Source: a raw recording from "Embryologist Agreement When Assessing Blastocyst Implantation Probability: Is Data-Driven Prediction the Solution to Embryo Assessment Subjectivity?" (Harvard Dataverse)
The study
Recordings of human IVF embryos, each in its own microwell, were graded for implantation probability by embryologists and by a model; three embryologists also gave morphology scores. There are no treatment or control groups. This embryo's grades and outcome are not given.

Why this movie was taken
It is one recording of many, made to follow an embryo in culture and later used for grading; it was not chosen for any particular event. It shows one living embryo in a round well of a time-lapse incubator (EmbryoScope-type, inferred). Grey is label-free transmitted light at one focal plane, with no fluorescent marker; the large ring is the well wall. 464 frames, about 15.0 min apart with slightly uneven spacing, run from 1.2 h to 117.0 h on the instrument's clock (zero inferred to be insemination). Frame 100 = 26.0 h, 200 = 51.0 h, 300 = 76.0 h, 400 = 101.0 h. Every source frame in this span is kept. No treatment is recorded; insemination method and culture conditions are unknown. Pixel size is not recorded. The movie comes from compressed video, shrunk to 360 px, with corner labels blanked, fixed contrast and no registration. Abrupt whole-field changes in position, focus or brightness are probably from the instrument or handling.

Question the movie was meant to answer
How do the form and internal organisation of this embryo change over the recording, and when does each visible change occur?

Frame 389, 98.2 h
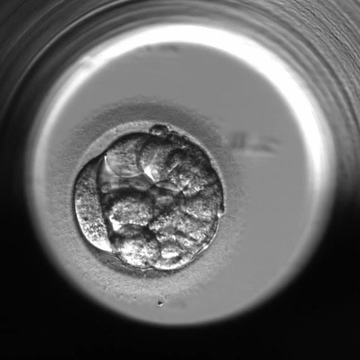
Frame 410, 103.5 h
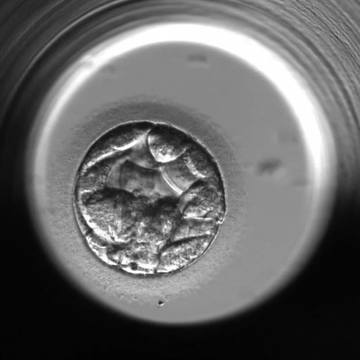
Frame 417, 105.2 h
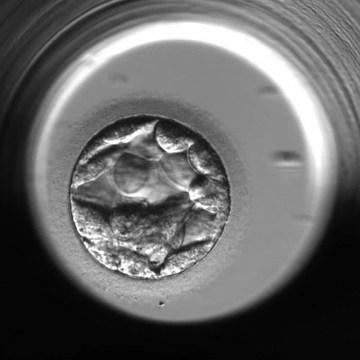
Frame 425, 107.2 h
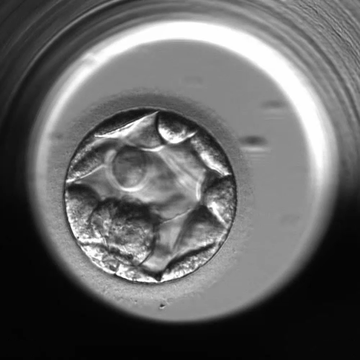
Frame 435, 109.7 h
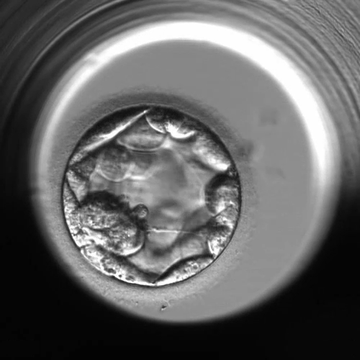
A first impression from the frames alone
First cavity is lost as the cell forming its wall appears to divide. Frames: at 97.0-98.2 h the left cell is a thinning crescent with a faint nucleus-like ring. By about 99.2 h it thickens and takes on radial texture, and by 100.0 h smaller lobes replace it. The cavity has gone by 100.7 h and refilling starts by 101.7 h. Inference: a single large cell sealed much of this early lumen, so its mitotic rounding may have opened the seal. The nucleus-like ring, rounding and lobes in one cell make this a more specific case than the later collapse.

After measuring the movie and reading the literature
First embryo cavity empties as wall cell swells
In one human embryo the first small fluid cavity disappeared from view within about an hour, while the large cell forming its left wall thickened and possibly divided, and it began to reopen one and a half to two hours later; neither the division itself nor a leak was shown.

No test of cause was possible: one focal plane, no chromatin, no leak assay, and no count of how often wall cells divide without cavity loss. What follows separates what is seen from what is inferred.

Seen, in one event in one embryo. From about 96 h a first cavity opened beside a large crescent-shaped cell on the left. That cell thinned from 33 px at 97.0 h to 27 px at 98.5 h as visible lumen area rose from 355 px at frame 386 to about 1250 px at 391-392. It then thickened to roughly 34-44 px by 99.5 h, with radial texture; its nucleus-like ring, clear at 382-384, was not distinct from 389. Visible lumen fell to 785 px at 99.5 h and 129 px at 99.7 h and was not seen at 100.0 h, when overlapping lobes lay where the cell had been. A slit returned by 101.5-102 h and a clear cavity by 103 h. The reader's sequence is confirmed, with the loss complete nearer 100.0 h than 100.7 h.

Could the single plane have produced it? It can exaggerate the loss: the scene changes abruptly at 395-396 and sharpness shifts slightly at 393-394. Area was falling before the abrupt change, drift was under 0.2 px, and the edges later retracted, so I doubt that it is the sole cause.

Inferred: mitotic rounding of the wall cell is about 60% likely; that it opened the seal, about 30%. The order is unresolved. The most regular trace rows show only 3-4 px of thickening while the lumen is at its peak, and the main thickening coincides with lumen loss. Passive recoil after a leak or contraction elsewhere fits as well or better.

Across four cavity losses in three of four embryos, one follows a clear split of a lumen-facing cell by about 30 min (later collapse here), this one is probable, GTKY_919 is ambiguous, and IHGN_482 goes against it because its large nucleated wall cell stays single. A roof cell here also appears to divide at 388-389 while the lumen grows. Division is not a general explanation in this small set.

The nearest paper opened says the blastocoel is believed to cycle through growth and collapse before stabilising (PMC9860129); human spontaneous collapse is well known, its mechanism called unclear (PMC10546075). The source paper was not available; its record does not mention the event. What remains is a well-timed example of a known behaviour. The deciding test in these data is to score first-cavity losses against wall-cell divisions across the 143 recordings, with a base rate.

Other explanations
(a) Contraction or a leak elsewhere, with the wall cell thickening passively as the lumen pressure falls: about 40%, the most likely single cause. For: thickening and loss are nearly simultaneous, several cells change shape at 394-397, edges retract. Against: a possible 3-4 px lead in the wall cell only. (b) Several cells rounding, dividing or recompacting and filling a small lumen without a junction leak: about 22%. For: roof cells change at 389-396. Against: later edge retraction suggests fluid loss, though projected outline was not reliably measured. (c) Rearrangement or rotation taking the lumen out of the plane as the main cause: about 6%. For: one plane, abrupt scene change at 395-396, small sharpness change at 393-394. Against: area was already falling before 395. (d) Handling or purely optical cause: about 2%; drift and background steady.

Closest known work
Nearest opened: PMC9860129 (passages), a review stating that the blastocoel is believed to go through cycles of growth and collapse before stabilising. Same: an early cavity lost and refilled. Differs: no wall-cell division in the passages read. PMC10546075 (opened, passages): meta-analysis of spontaneous collapse in human blastocysts; same loss and re-expansion; differs in treating prognosis, with the mechanism called unclear and compromised trophectoderm pumps or junctions as one proposal. PMC8096435 (opened, passages): mouse; cites Chan et al. 2019 for contractility limiting blastocoel size. PMC6912163 (opened, passages): mouse lumen expansion; no mitotic leak in the passages read. PMC11744050 (not opened, title and opening): mitosis and epithelial barrier leak in another epithelium. Chan et al. 2019 on mitosis-linked lumen collapse in mouse is recalled, not found: a lead only. Left as new: a timed description of one human first-cavity loss with a large wall cell changing shape; the causal link is not established.

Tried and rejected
Whole-outline area: overlay cut off the dark roof after 393, discarded. Inner-face trace from 395: face no longer one line, not used; upper rows at 389-392 are noisy. A claim that thickening clearly precedes lumen loss: withdrawn on re-reading the trace rows. Every lumen-facing division empties the lumen: against, roof cell at 388-389. Every early loss has its dominant wall cell dividing: against, IHGN_482. Not run: blind repeat of the lumen tracing, base rate of divisions, other focal planes (not supplied). The tool-call limit left no further test before this filing.

